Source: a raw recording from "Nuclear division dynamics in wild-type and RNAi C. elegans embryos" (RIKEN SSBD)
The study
The collection holds 3D time-lapse DIC recordings of early embryos, either wild type (N2) or with one gene silenced by RNAi, made to measure nuclear division dynamics.

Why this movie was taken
It is one recording of many, an embryo after RNAi of him-10 (R12B2.4); wild-type recordings in the same collection allow comparison. HIM-10 is known as a kinetochore protein (general knowledge, not from the record). How well the gene was silenced is not stated. Imaging is label-free DIC: no fluorescent marker, and grey levels are optical contrast. The six panels are six focal planes of the same embryo, 3.5 µm apart, in reading order, so a nucleus can pass from one panel to the next. Scale 0.158 µm per pixel as stated; frames were shrunk, so this may not apply to the displayed pixels. 180 frames, 40 s apart, 0 to 119.3 min; time since fertilisation is not recorded. Anterior is not marked. Each frame was divided by its median brightness, so overall brightness changes are not meaningful. 26 frames are missing and black. Nobody chose this recording for what it shows; it may be uneventful.

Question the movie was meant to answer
When and where do nuclei divide in the early embryo after him-10 RNAi, and do these dynamics differ from wild type?

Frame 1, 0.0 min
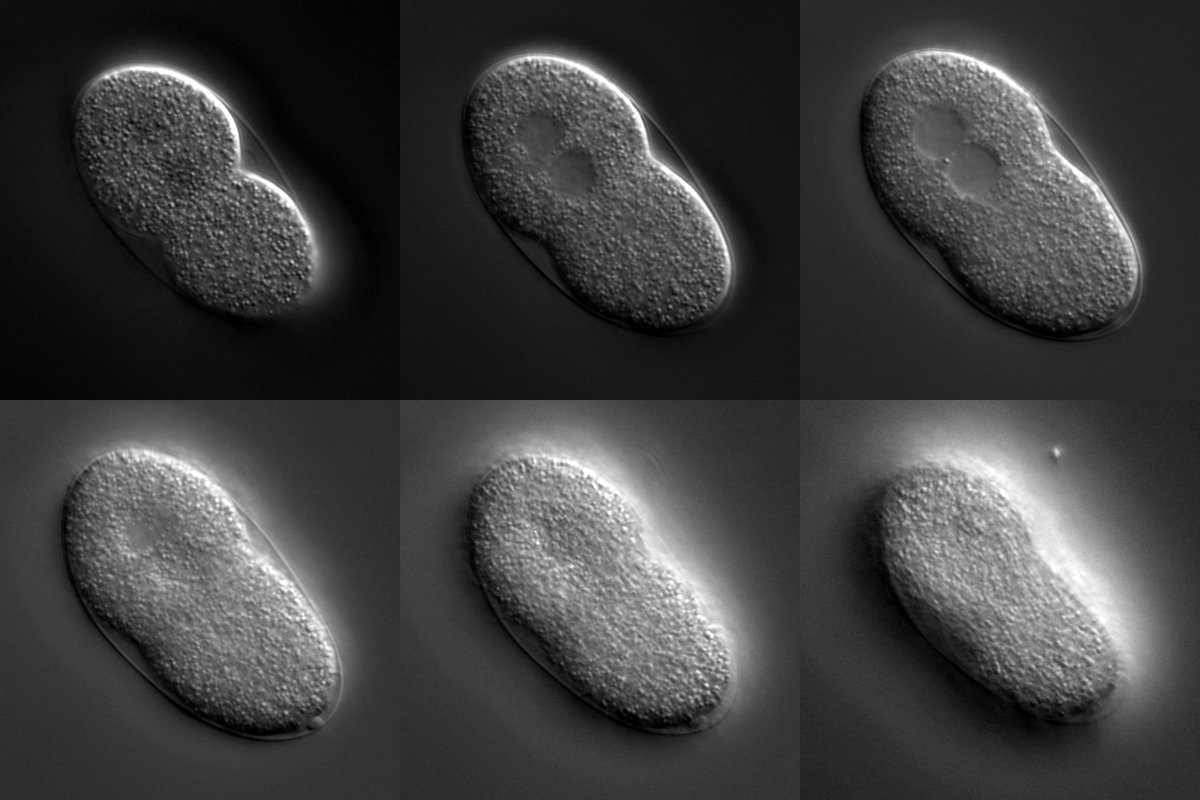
This is a one-cell *C. elegans* embryo preparing for its first mitosis. Egg and sperm each contribute a pronucleus; these appear as smooth discs because they exclude the yolk granules and other organelles that make the cytoplasm grainy in DIC. In wild type, sperm-derived centrosomes nucleate microtubules that draw the maternal pronucleus to the paternal one in the posterior half. The joined pair then centres and rotates, and a spindle forms. *C. elegans* chromosomes are holocentric, with kinetochores along their length, and HIM-10 belongs to the NDC80 complex that couples them to microtubules. Its loss is known to impair chromosome segregation, so the test comes at mitosis, through spindle behaviour and the number, size and timing of daughter nuclei.

Here two pronuclei of similar size are already touching, both in the same half of the embryo, with intact outlines, so mitosis has not begun. The deep waist is most likely the pseudocleavage furrow, a transient actomyosin constriction, since no membrane crosses the cell in the middle planes. The half holding the pronuclei is therefore probably posterior; a small body at the opposite pole may be a polar body, which would fit. Nothing yet reveals a him-10 defect, and none is expected before chromosomes attach to microtubules.

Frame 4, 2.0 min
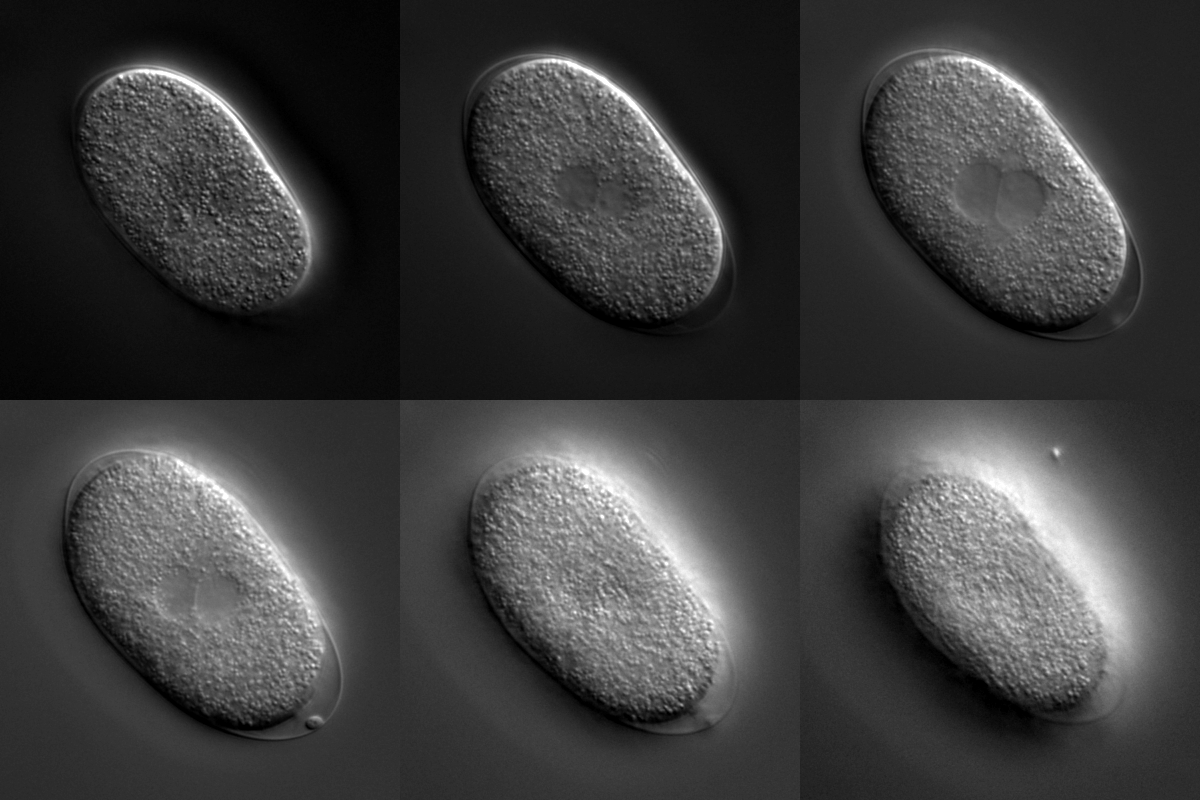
The embryo has finished pseudocleavage and is bringing its joined pronuclei to the cell centre, where the spindle will form. The furrow relaxes mostly in the first 40 s, and the cell becomes a smooth ellipsoid without being divided. That confirms it was pseudocleavage, probably ending as cortical actomyosin tension falls.

The pronuclear pair then travels from its probable posterior position to mid-embryo, mainly after 0.7 min, and turns as it goes. The line joining the pronuclei began roughly along the long axis and is now clearly oblique to it, so rotation is well under way but incomplete. In wild type, dynein pulling on centrosomal microtubules drives this, and the centrosomes flank the contact plane, so turning that plane lengthwise aligns the future spindle.

Both pronuclei keep clear outlines and a sharp boundary between them, so mitosis has not visibly begun. Centration looks normal, as expected for a step that does not need kinetochores; it says nothing yet about HIM-10.

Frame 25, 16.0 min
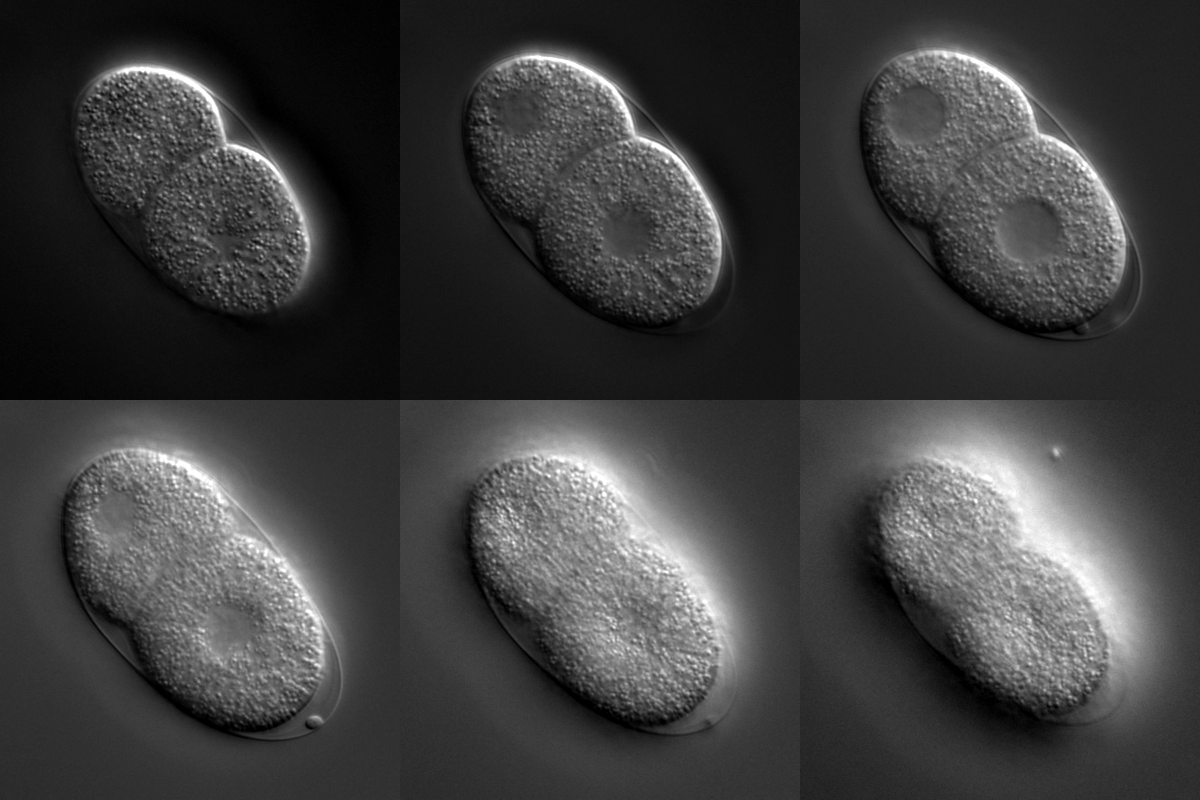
The embryo completes its first mitosis and divides unequally. By 4.0 min the pronuclear outlines are mostly gone, a pale spindle then lengthens across mid-embryo, and at 6.7 min the furrow cuts in, mainly from one side. Spindle lengthening and furrow onset keep the same pace as in a wild-type embryo of this collection, so the poles do not visibly separate early. A single nucleus has re-formed on each side by 10.0 min. The new border is visible in the outermost plane by then but becomes clear in the middle planes only at about 14–16 min; it lies in the direction that DIC shows poorly, so this is not evidence of slow cytokinesis.

The cell on the polar-body side is larger, so it is probably AB (anterior) and the other P1, supporting the axis inferred earlier. In wild type, stronger posterior cortical pulling displaces the spindle to make this asymmetry. AB's nucleus re-forms near the division plane, then swells and becomes central, while granules near it line up radially, probably along astral microtubules before its next mitosis. P1's nucleus stays nearer the posterior pole.

Small clear patches near the division plane at 11.3–13.3 min could be spindle remnant or lagging chromatin, and are not evident by 16.0 min. One main nucleus per cell argues against gross segregation failure, but DIC cannot exclude missegregation.

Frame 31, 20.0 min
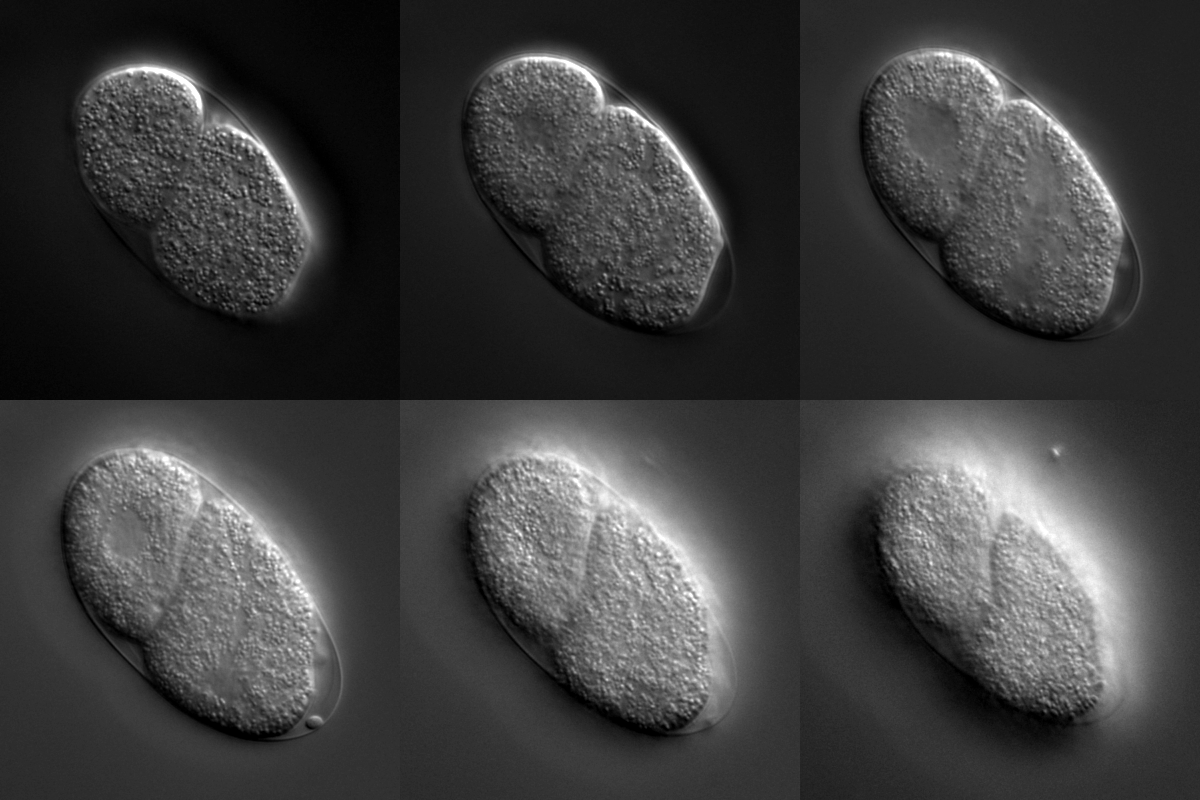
AB enters mitosis ahead of P1. Its nucleus is large and round until 16.7 min, smaller by 18.0 min, barely outlined at 18.7 min and replaced by a diffuse pale spindle region at 19.3 min, as expected when the envelope breaks down. In the last 40 s AB lengthens abruptly, oblique to the embryo's long axis, flattening and tilting its border with P1. Pale zones toward opposite ends of AB in a middle plane suggest separating spindle poles, as in anaphase, but no furrow crosses the cell yet.

P1 keeps its nucleus, which moves inward, enlarges and becomes oval with a softer edge, so P1 is probably in late prophase. AB dividing first is normal; in wild type, polarity makes P1 enter mitosis later.

AB elongates about 1.3 min after its last faint nuclear outline. In zygotes whose kinetochores cannot hold chromosomes to both poles, the poles come apart too early (PMC6303103), so this interval is a test of HIM-10. Two wild-type embryos of this collection take about the same time, and AB elongates 13.3 min after the first furrow here against about 12.6 and 13.3 min in them. At 40 s sampling there is thus no sign of early pole separation or delay, although chromosomes cannot be resolved.

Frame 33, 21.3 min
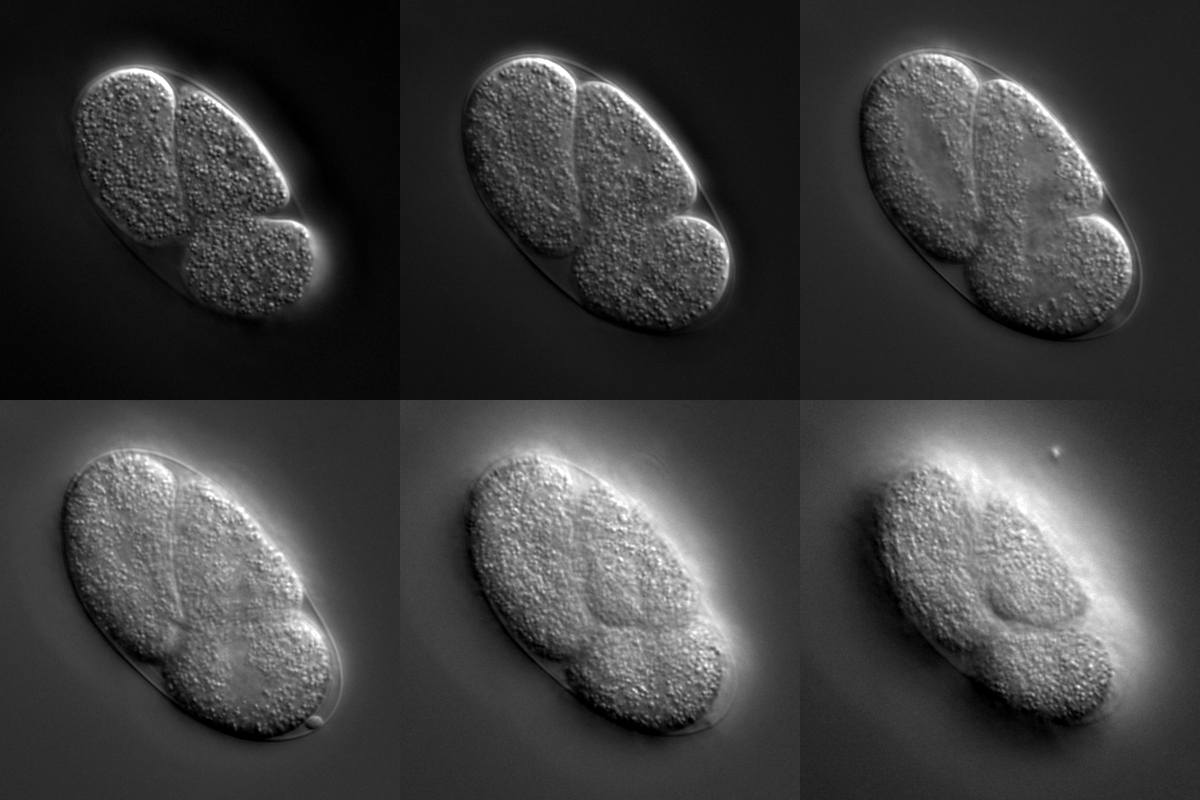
AB is now in cytokinesis, which confirms that its sudden lengthening was anaphase. The furrow cuts in mainly from AB's outer side: it separates the daughters in the outermost planes, but their cytoplasm still looks continuous in the middle ones. Pale areas lie on either side of the furrow, probably where spindle poles and chromatin have moved apart, though no daughter nucleus has a clear outline.

The oblique spindle has placed one daughter at the anterior pole, probably ABa, and the other along P1's flank, probably ABp. P1 is pushed to the opposite side and lengthens, so their border now runs more nearly along the embryo. In wild type, this skewing within the shell marks ABp's side as dorsal.

P1 has lost its round nuclear outline and shows an elongated pale zone along its length, probably a forming spindle, so it has entered mitosis after AB as expected. Cytokinesis can proceed despite kinetochore defects, so AB's furrow does not show that chromosomes segregated correctly.

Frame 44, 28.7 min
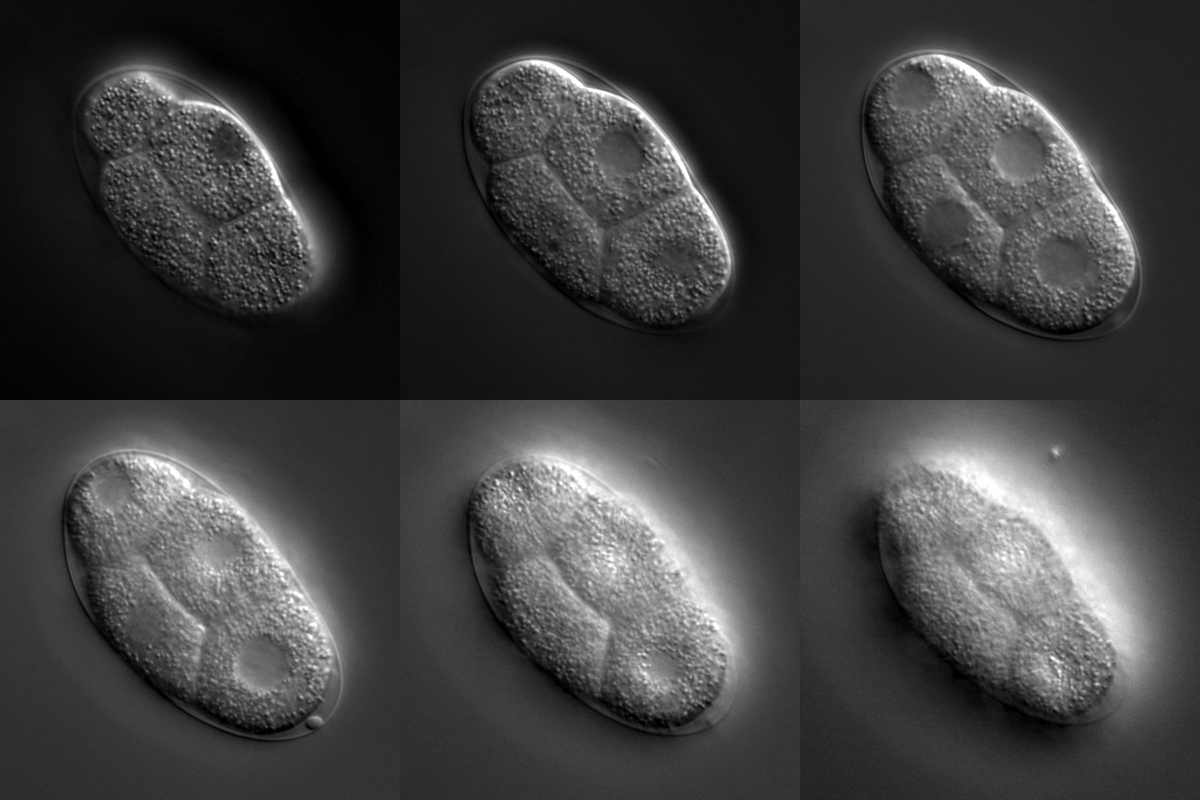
P1 completes the second round of division, giving the four-cell embryo, and all four cells have returned to interphase with one main nucleus each. By 22.7 min a continuous border separates ABa from ABp, while P1 is still undivided and stretched along the flank. By 24.0 min P1 has split into a smaller cell at the posterior pole, probably P2, and a larger one, probably EMS. AB's lead is kept: ABa and ABp have clear round nuclei by 25.3 min, when those of EMS and P2 are at most faint; by 28.7 min all four are distinct, the AB pair largest.

The cells pack as the wild-type rhombus, with EMS touching both AB daughters and P2 against ABp. In wild type, this contact lets P2 signal through Notch to ABp. The P2–ABp border fades at 28.7 min, probably because the flattening contact is oblique, since it was distinct earlier.

No extra nuclei are evident, arguing against gross segregation failure, but silencing may be partial and DIC cannot show chromosome losses.

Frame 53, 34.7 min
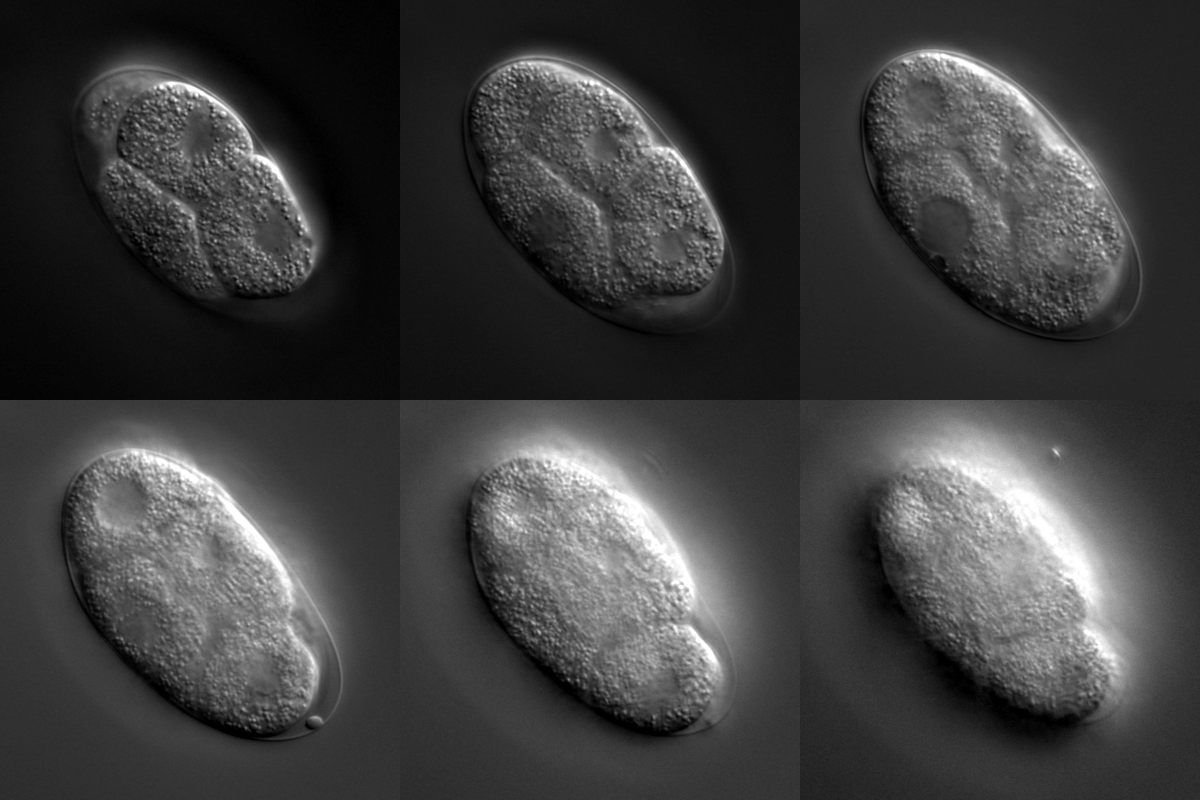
ABa and ABp go through mitosis together and begin splitting into four cells, while EMS and P2 wait with intact nuclei. Both AB nuclei are large and round at 30.7 min, small and ill-defined by 32.0–32.7 min, and mostly gone by 33.3 min. By 34.7 min, rounded AB daughters bulge into the outermost planes at one face. At the opposite face an indentation, barely present at 33.3 min, cuts deeply between ABa's and ABp's other halves. The spindles therefore lay largely along the viewing axis, as in the wild-type left-right division, so the middle planes cannot show whether cytokinesis is complete.

The AB-derived cells at one face sit further anterior than those at the other, resembling the wild-type chiral skew, though focal order is unstated. Pale discs in several daughters may be re-forming nuclei or spindle-pole regions, so segregation cannot yet be judged. The AB pair's synchrony and lead over EMS and P2 look normal, giving no clear sign of a him-10 delay.

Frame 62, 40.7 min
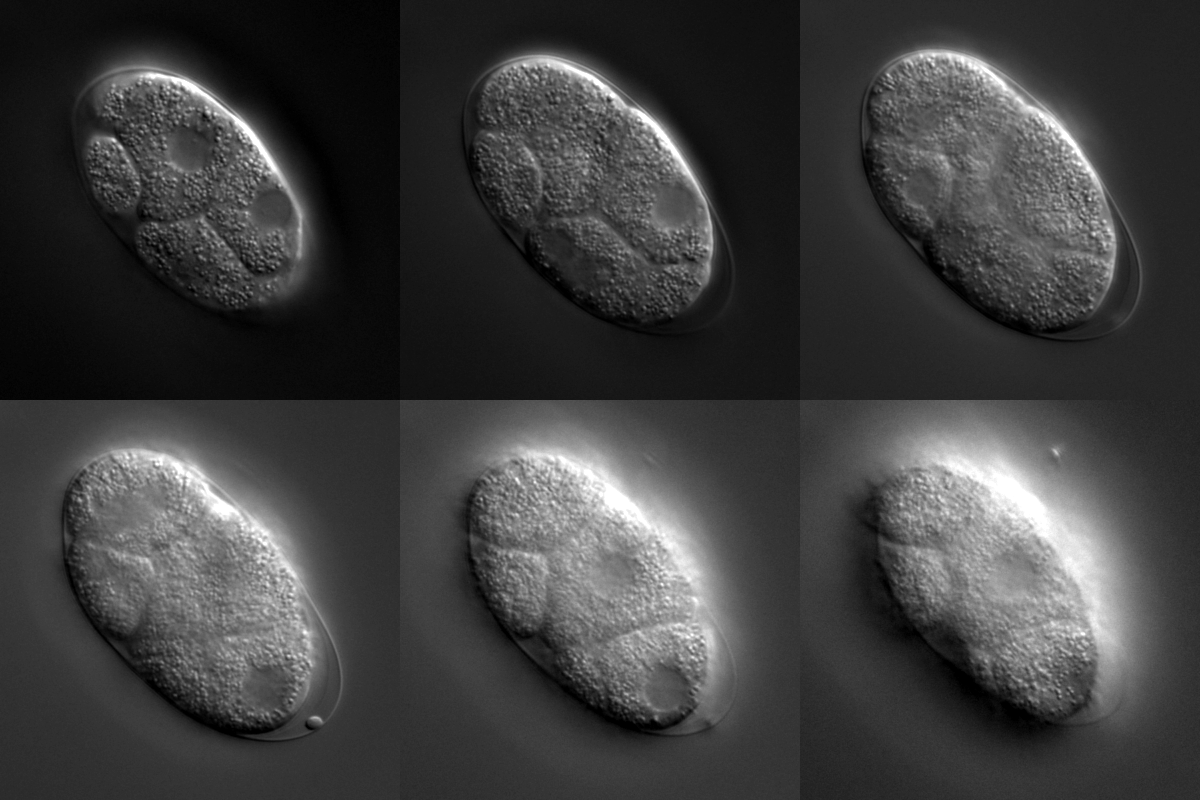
EMS divides next, taking the embryo from six cells to seven, while P2 enters mitosis last. EMS's large nucleus gives way to an irregular pale zone by 36.0 min. At 38.7 min EMS is stretched along the embryo's long axis, and by 40.0 min a border separates a compact rounded cell beside P2, probably E, from a more anterior one, probably MS. In wild type, Wnt and Src-dependent signals from P2 orient this spindle and specify E as the gut founder, so the lengthwise division suggests orientation is intact. E shows a faint nucleus by 40.7 min; MS's is less certain.

P2 keeps a round nucleus through 38.7 min, then shows only a diffuse pale region, consistent with envelope breakdown.

The AB division is now resolved: four round nuclei, one per daughter, sit at different depths, and the gaps around the rounded cells close as they flatten together. The order AB, EMS, P2 matches wild type. No extra nuclei are evident, so gross missegregation remains unsupported.

